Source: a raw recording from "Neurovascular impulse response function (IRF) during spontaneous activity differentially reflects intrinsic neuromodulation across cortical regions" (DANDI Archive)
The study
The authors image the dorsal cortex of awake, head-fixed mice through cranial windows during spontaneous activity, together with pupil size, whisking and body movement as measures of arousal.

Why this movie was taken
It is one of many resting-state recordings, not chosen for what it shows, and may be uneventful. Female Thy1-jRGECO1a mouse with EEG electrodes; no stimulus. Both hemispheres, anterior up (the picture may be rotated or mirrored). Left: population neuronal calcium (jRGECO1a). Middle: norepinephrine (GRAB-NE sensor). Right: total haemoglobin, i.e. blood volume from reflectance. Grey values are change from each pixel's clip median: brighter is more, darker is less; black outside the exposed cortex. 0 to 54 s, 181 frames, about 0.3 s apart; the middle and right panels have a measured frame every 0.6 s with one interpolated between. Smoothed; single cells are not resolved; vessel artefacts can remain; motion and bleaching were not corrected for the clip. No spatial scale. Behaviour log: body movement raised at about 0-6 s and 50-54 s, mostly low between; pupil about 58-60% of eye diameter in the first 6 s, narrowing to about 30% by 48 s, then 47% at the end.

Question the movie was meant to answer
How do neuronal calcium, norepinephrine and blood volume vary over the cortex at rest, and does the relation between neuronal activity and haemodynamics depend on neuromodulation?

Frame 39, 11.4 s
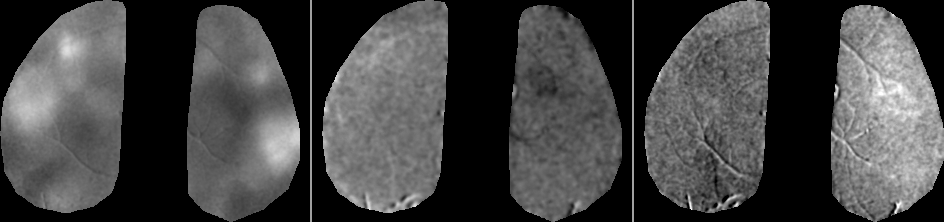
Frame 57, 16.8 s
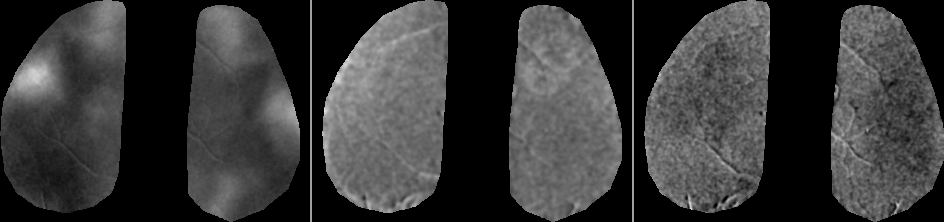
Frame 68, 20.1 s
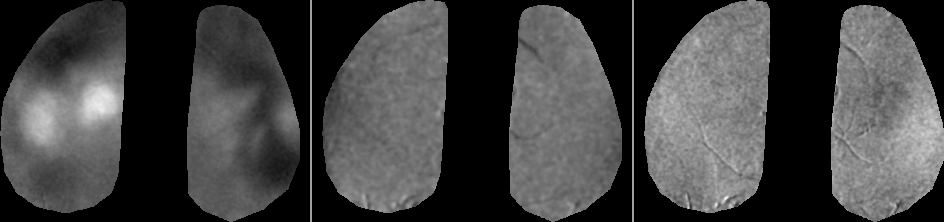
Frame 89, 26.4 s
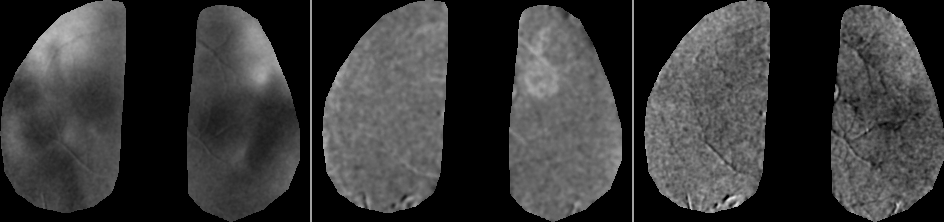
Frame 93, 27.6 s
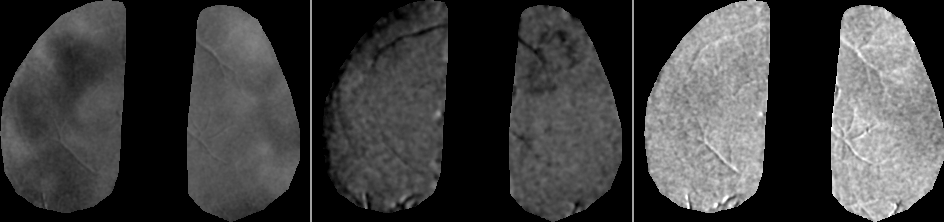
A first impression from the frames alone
Focal GRAB-NE dips appear where neurons fired about 1-2 s earlier. Frames: local dark GRAB-NE patches recur where calcium had recently been high. Anterior firing at 11.1-12.3 s goes with an anterior dip at 12.3 s. The lateral focus at 12.3-13.2 s precedes a lateral dip at 13.8 s. Anterolateral firing at 21.0 s precedes a dip at 23.1 s. The lateral focus at 36.9 s precedes a dip at 38.4 s. The anterolateral flash at 44.7 s precedes a dip at 46.2 s. Some dips lie under blood gain (23.1 s), but at 38.4 s no matching blood core is seen. Knowledge: locus coeruleus release is usually diffuse, and flavoprotein autofluorescence under blue excitation can rise and then undershoot after activity. Inference: the dip may be a metabolic undershoot, an oxygenation residual or a real local fall in norepinephrine. Any of these would put an activity-locked component into a signal used as a global neuromodulator readout. The notes treat these dips singly and do not report them as a repeated response.

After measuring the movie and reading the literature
Norepinephrine signal dips locally as blood volume rises
In two of three mice, about one second after a patch of cortex becomes active the fluorescent norepinephrine signal there usually dips as local blood volume rises, probably because the correction for blood absorbing the light is incomplete, although in the original movie's left hemisphere blood volume alone does not account for the whole dip.

What could not be tested comes first: these movies hold total haemoglobin only, the mutant-sensor mouse has no calcium channel and shows the opposite GRAB-HbT sign, there is no sensor-free mouse, and motion was not measured. Cause is therefore inferred.

What is seen: when a patch of cortex fires spontaneously, the norepinephrine sensor over it brightens slightly and then usually dips for one to two seconds. GRAB was below baseline at 0.9-1.8 s in 57 of 72 events of this movie and in 214 of 282 events over four movies of mice 332 and 335. One of those movies is weak (45 of 79), and mouse 306 shows no mean dip (43 of 74 negative). The mean is -0.59 +/- 0.09% in the left hemisphere and -0.19 +/- 0.07% in the right. It survives comparison of each focus with its surround without mean removal and exceeds shifted nulls, so averaging or excerpting is unlikely to have produced it.

The reader left blood, metabolism and norepinephrine open. Blood is the best-supported main contributor. GRAB mirrors local HbT, trailing it by 0.3-0.6 s in this movie. In all eight hemispheres of the two mice it also mirrors the blood changes that local calcium does not explain. In three hemispheres of mouse 335 the relation is the same whichever part of the blood signal is used, as absorption predicts, and adding HbT more than halves the calcium-locked fall in seven of eight.

The exception is the hemisphere the reader pointed to. In the main movie's left hemisphere the fall is about three times larger per unit of calcium-predicted blood than of other blood (-1.54 against -0.46), HbT removes only about 37% of the calcium-locked lobe, and six of eight events without a blood rise still dip. Something else locked to calcium is probably present there: an oxygenation residual, a metabolic or pH effect, or a real norepinephrine fall. At 38.4 s HbT at the trough was modestly raised but the map match was weak.

A closely matching imaging system corrects fluorescence with literature pathlengths and spatially constant coefficients, which could leave such residuals; that it applies here is inferred, because the source paper was not accessible. The zero-lag brightening fits the 3-9% red-indicator crosstalk measured by that lab.

Blood contamination of widefield GRAB-NE is already published (PMC12119086), and a rise followed by a blood-driven drop is known for flavoprotein imaging (PMC5759369). What remains is modest: in two of three mice the corrected norepinephrine map carries a local, largely blood-linked component. Regressing blood on calcium and norepinephrine could then mimic an inhibitory norepinephrine effect (inference), which measured HbO and HbR could check.

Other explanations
(a) Real local fall in norepinephrine, about 15%. For: extra calcium-locked part in mouse 332; opposite sign with the mutant sensor; NE fall could accompany dilation. Against: GRAB trails HbT, so it is unlikely to drive the dilation (sensor kinetics could add lag); absent in a third GRAB-NE mouse; GRAB also mirrors blood that local calcium does not explain; two-photon work finds local NE positively related to firing (PMC11134306).

(b) Oxygenation residual (HbO/HbR mix not captured by HbT). Counted within the haemoglobin explanation; it could supply the calcium-locked excess in mouse 332, but cannot be tested here.

(c) Metabolic or pH effect (flavoprotein undershoot, acid quench), about 15%. For: the calcium-locked excess in main left. Against: absent in mouse 306; PMC12119086 argues pH effects on GFP are small near pH 7. Untested without sensor-free mice.

(d) jRGECO1a crosstalk: wrong sign and lag for the dip. It may explain the zero-lag positive component (roughly +4 to +6% of calcium dF/F in 8 of 9 hemispheres); 3-9% crosstalk was measured by that lab. Flavoprotein rise is an alternative.

(e) Processing: interpolation, mean removal, detrending, saturation, about 3%.

(f) Motion or defocus, about 5%: not measured; focal lagged dips are not expected from it.

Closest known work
Nearest: PMC12119086 (opened): widefield GRAB-NE1m responses resembled those of plain GFP and were attributed to haemodynamic occlusion. Same: blood-related signal in GRAB-NE. Differs: averaged on locomotion, gratings and mismatch, not on local spontaneous calcium, and not these haemoglobin-corrected maps. 

PMC11177117 (opened): matching jRGECO1a + GRAB-ACh system, 525/625 nm reflectance, fixed-coefficient correction, 3-9% crosstalk. Differs: ACh sensor; I saw no report of a residual dip.

PMC5759369 (opened): uncorrected flavoprotein fluorescence rises, then falls below baseline at about 2 s; not after haemoglobin correction. Same shape, other fluorophore.

PMC11134306 (opened): local GRAB-NE2h positively predicts firing in PFC, opposite sign.

Left as new: only the description of a calcium-triggered, blood-mirroring residual in corrected GRAB-NE maps in 2 of 3 mice, and the unexplained calcium-locked excess in mouse 332.

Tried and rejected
Mean-subtraction or detrending artefact: rejected by focus-minus-annulus and gain-only simulation.
Interpolated frames: regressions use measured frames only; event averages include interpolated frames, which blur timing by up to 0.3 s but cannot create a dip.
'HbT explains everything': rejected for mouse 332, especially main left.
'HbT removes half or more of the calcium-locked fall', stated in my first draft: wrong for main left once the negative lobe is separated from the zero-lag rise (about 37%).
Dip scaling with calcium size: r -0.34 to +0.24, no consistent relation.
Vessel-shaped structure as proof of absorption: too weak.
Slope map as a per-mouse fingerprint: same-mouse r 0.63, 0.86, 0.48, 0.27 against -0.15 to 0.49 between mice; overlapping, suggestive only.
Mutant sensor as reproducing the artefact: it does not, sign is opposite.
Excerpting: one 54 s clip per recording, contrast set per clip but values rescaled to dF/F; clip-median subtraction cannot make a lagged local dip. Spatial smoothing can widen it.

